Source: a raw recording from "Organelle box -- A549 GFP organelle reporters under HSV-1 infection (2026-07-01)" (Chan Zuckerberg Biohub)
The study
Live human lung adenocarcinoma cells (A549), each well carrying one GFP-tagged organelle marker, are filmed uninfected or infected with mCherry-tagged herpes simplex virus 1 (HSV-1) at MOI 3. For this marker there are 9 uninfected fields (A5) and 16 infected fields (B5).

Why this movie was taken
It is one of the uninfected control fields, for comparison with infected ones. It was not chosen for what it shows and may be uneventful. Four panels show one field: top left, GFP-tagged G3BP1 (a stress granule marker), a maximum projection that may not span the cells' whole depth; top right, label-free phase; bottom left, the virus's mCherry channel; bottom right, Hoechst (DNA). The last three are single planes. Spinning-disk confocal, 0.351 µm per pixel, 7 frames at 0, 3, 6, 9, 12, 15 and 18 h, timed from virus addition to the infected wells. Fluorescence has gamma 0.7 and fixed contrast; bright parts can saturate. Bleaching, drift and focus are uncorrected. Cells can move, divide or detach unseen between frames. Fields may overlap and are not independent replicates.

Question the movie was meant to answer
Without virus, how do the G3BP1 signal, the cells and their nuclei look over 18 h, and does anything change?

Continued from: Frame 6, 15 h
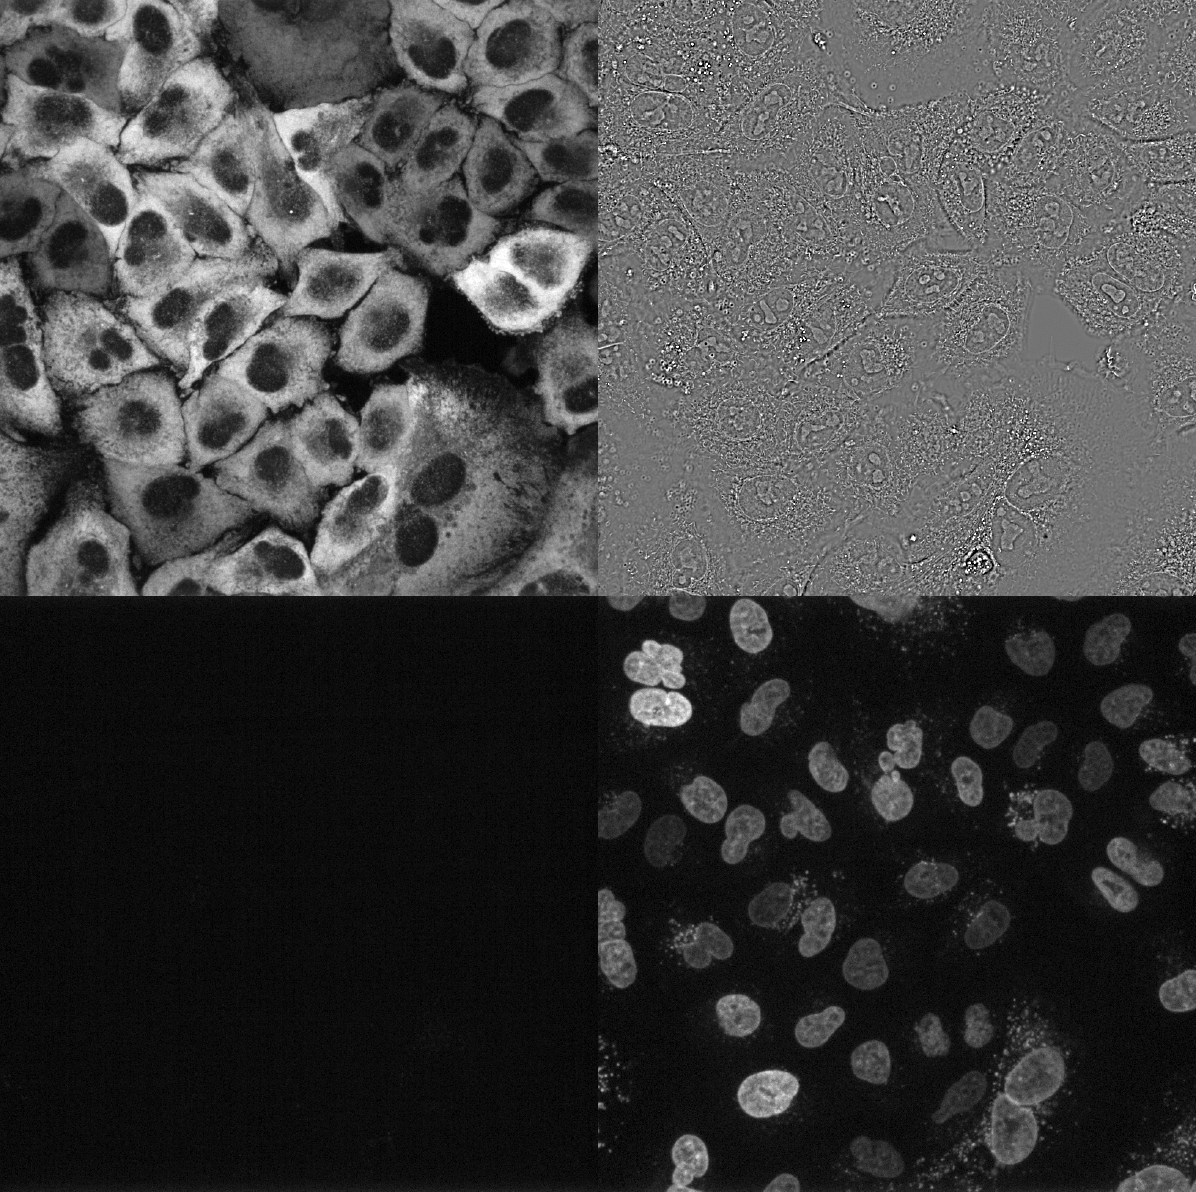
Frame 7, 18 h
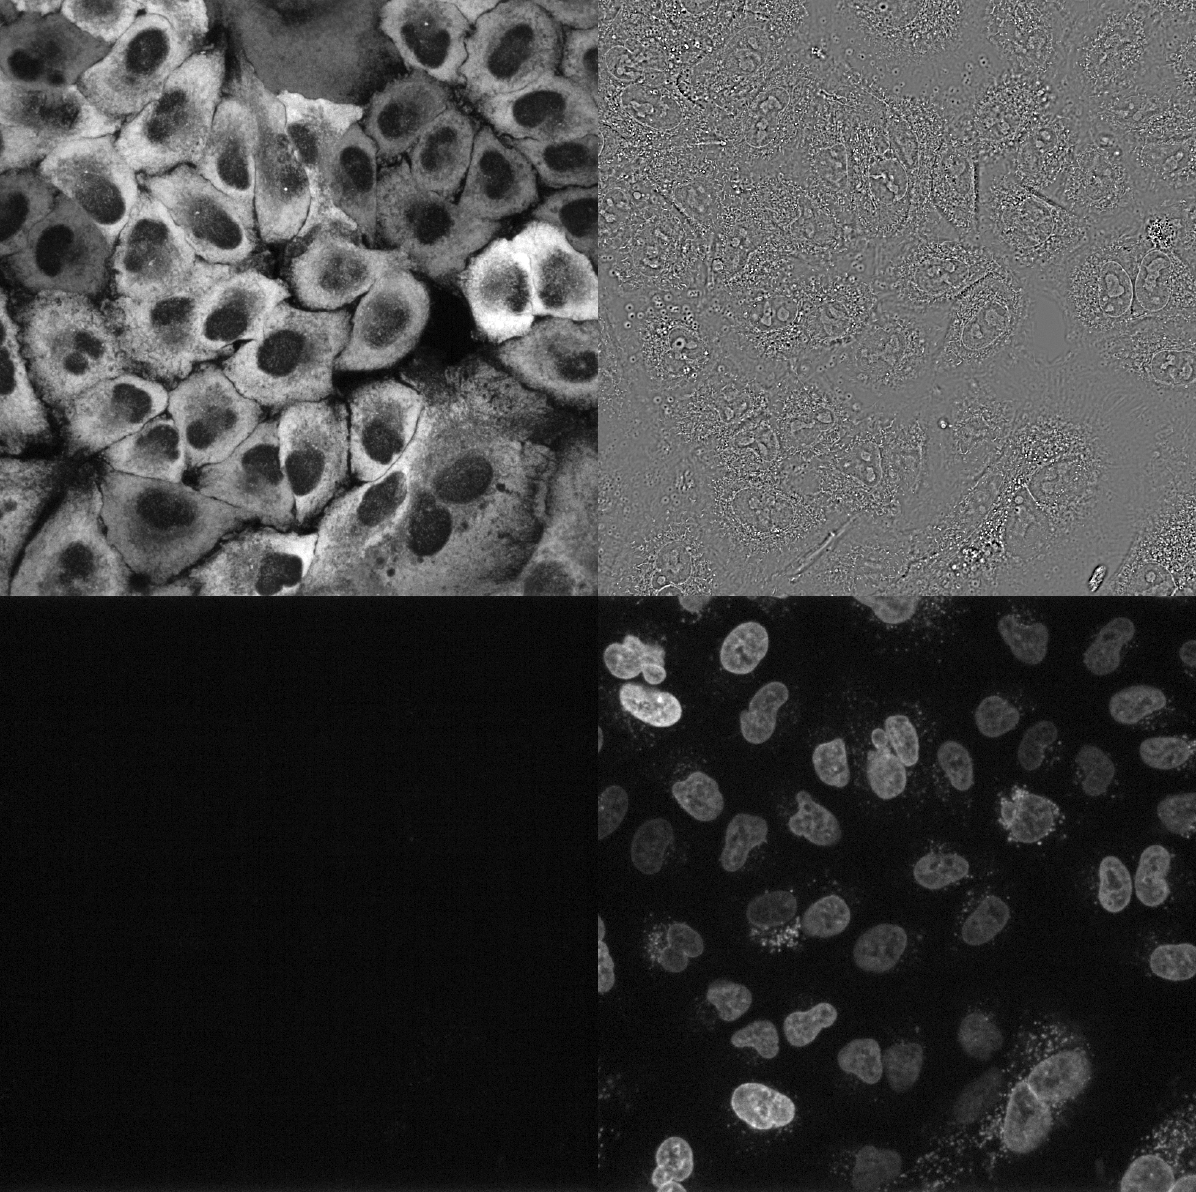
The uninfected cells end the 18 h still proliferating, now close to confluence. In the left central cluster, one broad cell with a round nucleus has become two smaller, adjoining cells with smaller nuclei that exclude G3BP1, so mitosis and envelope re-formation probably finished unseen. One right-hand-island cell's nucleus has turned coarse and angular, possibly early prophase, though Hoechst puncta gathered around and over it could mimic this.

The cell beneath the bright pair has spread into the remaining gap, while the giant cell keeps both nuclei and its streaked front there. Cells are closing the space by spreading as well as dividing, and now cover about 95% of the field.

A small DNA body persists near the micronucleated cell's nucleus. A neighbour's nucleus is pressed close, but the body coincides with a G3BP1-free void on the micronucleated cell's side of the boundary, so it probably still belongs to that cell. G3BP1 remains cytoplasmic with only isolated dots, and the virus channel is dark: growth and crowding caused no visible stress granule response. A continuous dark boundary now separates the bright pair, which is best read as two cells.

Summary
G3BP1 is an RNA-binding protein that stays dispersed in the cytoplasm while translation runs. In other work, mRNA released from polysomes when translation stalls drives it into stress granules (PMC10824102). In these uninfected A549 cells it remained diffuse and largely outside interphase nuclei from 0 to 18 h. The cells meanwhile moved and proliferated. Loose islands at 0 h rearranged by 3 h, when a probable daughter pair appeared, and two more followed by 6 h. At 9 h one cell had rounded, with a ragged bar of chromosomes and G3BP1 throughout, consistent with an open nuclear envelope. Another had speckled chromatin while still excluding G3BP1, fitting prophase. By 12 h each had probably become two cells with G3BP1-free nuclei, in a burst that took visible nuclei from about 38 to 47. More pairs appeared at 15 and 18 h. Over the movie visible nuclei rose from roughly 30 to nearly 50, though migration into the field contributes an unknown share. Division and spreading together took cell cover from about 70% to 95% of the field, leaving one small gap beside the giant cell.

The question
Without virus, G3BP1 stays cytoplasmic with only isolated dots in some cells, and no sampled frame shows a widespread stress granule response. Nuclei are often lobed and change through mitosis, most clearly at 9 h. The layer becomes much more crowded between 0 and 18 h, but because it also spreads, covered area per visible nucleus falls only by about a tenth. The virus channel stays essentially dark, apart from faint specks that are probably autofluorescence. The movie answers clearly for this field at these times. It answers only partly for uninfected cells generally: it is one of nine fields, granules that form and dissolve within 3 h would be missed, and small or out-of-range foci could escape. This movie has no stressed control of its own, but in two infected fields imaged the same way some cells carry many cytoplasmic G3BP1 foci by 6 h. Such a response can therefore be seen with this marker and is absent here.

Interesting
1. Some cells carry one or two bright G3BP1 dots, often near the nucleus (0, 9, 15 h). They could be a centrosome-associated pool, a small condensate or a tag aggregate. Their presence is clear, their identity unknown. Staining for pericentrin and endogenous G3BP1, plus cycloheximide, which inhibits stress granules, would help separate these.

2. The giant cell at the lower right keeps two large nuclei throughout and never visibly divides while its neighbours do. It may be polyploid and arrested or slow-cycling; I am confident of the persistence, not the cause. Its surrounding Hoechst puncta may be dye in lysosomes. Longer filming, DNA content, EdU, senescence markers and LysoTracker would test this.

3. One cell has small DNA bodies beside its nucleus from 0 h, fewer by 9 h and one still at 18 h. Two other cells are joined by a fine DNA thread that lengthens between 0 and 3 h and is gone by 6 h. These are probably micronuclei and a chromatin bridge from missegregation. In other systems micronuclei can rupture and recruit cGAS, though live imaging disputes that this activates it strongly (PMC10837050). Z-stacks with lamin B1, centromere and cGAS labels would test this.

